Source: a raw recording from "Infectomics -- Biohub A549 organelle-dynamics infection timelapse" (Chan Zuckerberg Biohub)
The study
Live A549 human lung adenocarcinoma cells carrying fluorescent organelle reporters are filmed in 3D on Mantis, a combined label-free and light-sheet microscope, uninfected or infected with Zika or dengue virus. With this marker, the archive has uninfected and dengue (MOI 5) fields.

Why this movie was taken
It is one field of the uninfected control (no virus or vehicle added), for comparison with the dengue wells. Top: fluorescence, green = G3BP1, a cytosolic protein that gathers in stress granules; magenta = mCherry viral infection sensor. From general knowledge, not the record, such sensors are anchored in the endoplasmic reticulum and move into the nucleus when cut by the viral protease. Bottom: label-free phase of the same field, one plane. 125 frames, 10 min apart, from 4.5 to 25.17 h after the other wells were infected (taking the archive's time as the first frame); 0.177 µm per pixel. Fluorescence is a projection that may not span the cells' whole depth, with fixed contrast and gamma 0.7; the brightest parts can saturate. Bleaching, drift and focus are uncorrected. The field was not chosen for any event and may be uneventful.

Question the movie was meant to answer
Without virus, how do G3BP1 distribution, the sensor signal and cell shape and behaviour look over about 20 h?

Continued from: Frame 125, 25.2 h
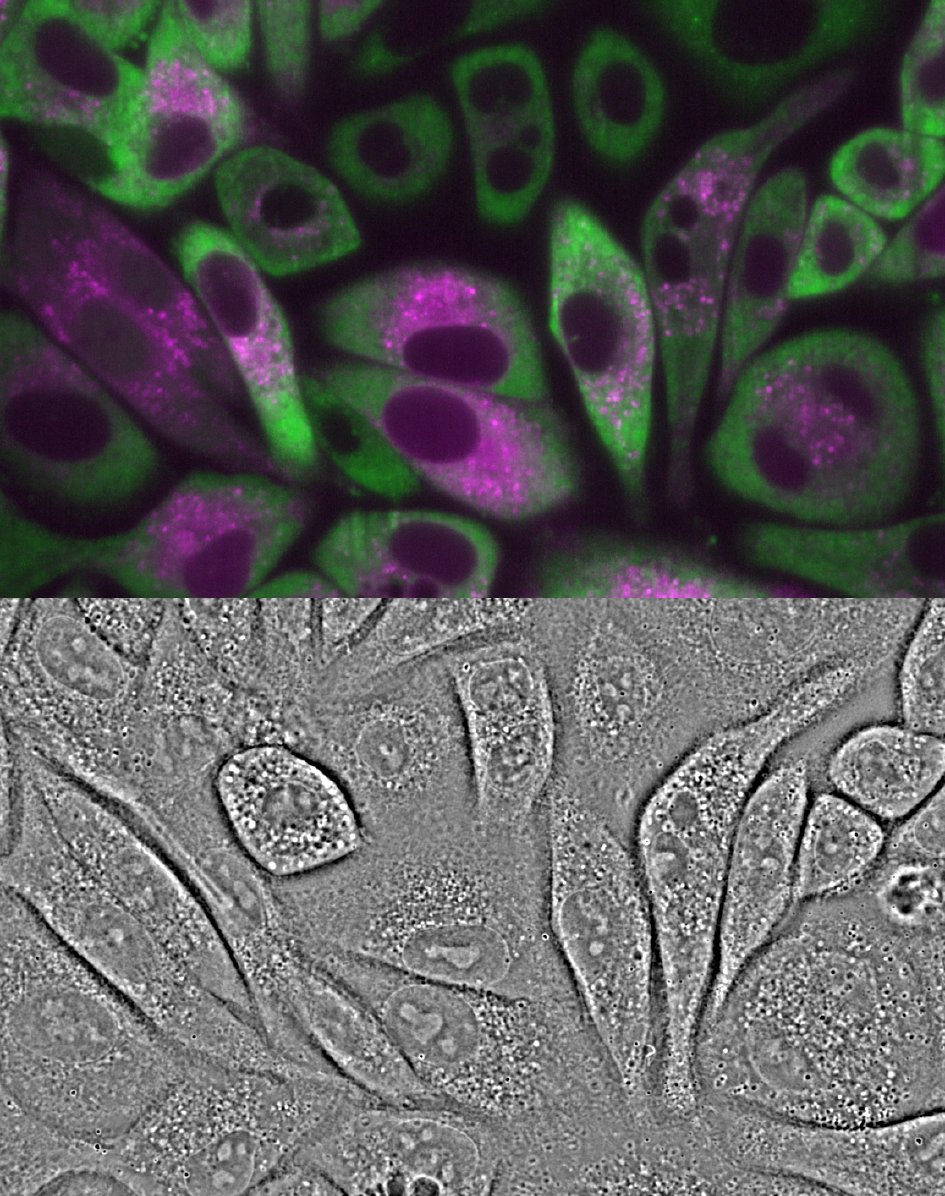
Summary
This uninfected A549 layer keeps moving and dividing while G3BP1 stays dispersed in the cytosol. In other work G3BP1 condenses when mRNA leaves polysomes under stress (PMC10824102); no convincing granules formed from 4.5 to 25.2 h. The sensor remained mainly in juxtanuclear puncta, probably lysosomal.

Cells repeatedly lost and regrew processes (4.7, 10.8 and 15.5 h), as tension apparently outpaced adhesion. The triangular cell entered mitosis at 6.8–7.0 h, split by 7.3 h, and its daughters had nuclei excluding G3BP1 by 8.2 h. The large upper-left cell collapsed at 11.2 h, respread by 13.5 h, then swelled and lost its border and G3BP1 between 16.5 and 16.7 h, probably by membrane rupture. A cell at the right edge probably divided at 17.5–18.0 h. A late set of mitoses followed: the elongated left cell (21.0–21.3 h), the lower-left cell (22.3–22.8 h), another near the right edge (22.7–23.0 h), and the upper binucleate cell, which became three cells (22.2–23.2 h). The field ended more crowded with smaller cells. The G3BP1 losses at 7.3 and 16.8 h were acquisition and sampling-depth effects.

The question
The movie answers this partly, and most clearly for G3BP1. Without virus, G3BP1 is smooth, excluded from interphase nuclei and variable between cells (4.5, 6.8, 9.7, 25.2 h). It floods the nuclear area during mitosis (7.0, 21.0, 22.2 h). The bright vesicle-laden cell's apparent two-channel spots are sensor puncta over strong G3BP1, which rises only a few percent at them, so overlays could mislead granule counting. Overall G3BP1 brightness roughly halves, which may be bleaching.

The sensor forms puncta plus a nuclear haze that is stronger in sensor-rich cells and shows no sustained rise. In measurable nuclei it did not exceed the surrounding cytoplasm, whereas in one dengue field of this experiment some nuclei exceeded it more than fivefold from about 12.5 h. A published reporter likewise saw no nuclear rise in uninfected cells (PMC9640912). The mCherry baseline steps down at 8.3 h and up at 16.5 h even in empty areas, so thresholds need background subtraction. Shape is dynamic, with frequent division and probably one death. One field cannot give population rates.

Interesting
1. The binucleate cell pooled both nuclei into one branched plate (22.2–22.8 h), separated four chromosome masses at 23.0 h, and made only three cells, the middle one with at least two nuclear areas. It stayed rounded about 50 minutes, against about 20 for a neighbour. Extra centrosomes could cause this and yield aneuploid daughters; in other lines, tetraploid cells with defective p53 divide multipolarly more often (PMC3208627). I am confident of four masses and three cells, less of the cause. Test: image labelled histone, centrosomes and tubulin, then follow the daughters.

2. The vesicle-laden cell lost most of its large round vesicles: about 25–35 high-contrast ones until 12.5 h, and about 6–15 after 17 h. Its sensor puncta also dimmed. It may be consuming lipid droplets or resolving swollen endolysosomes. The gradual loss is fairly clear, though focus could contribute; their identity is unknown. Test: lipid-droplet and LAMP1 markers, with lipase or PIKfyve inhibitors.

3. The upper cell of the central pair rotated its nucleus and sensor cluster twice in the same sense, by about 150° (4.5–7.2 h) and 140° (18.2–20.0 h), almost a full turn with a long pause, while its partner's cluster changed little. This may be nuclear rotation with the centrosome. I am confident of the movement, not the mechanism. Test: label centrosomes and microtubules, and inhibit dynein.

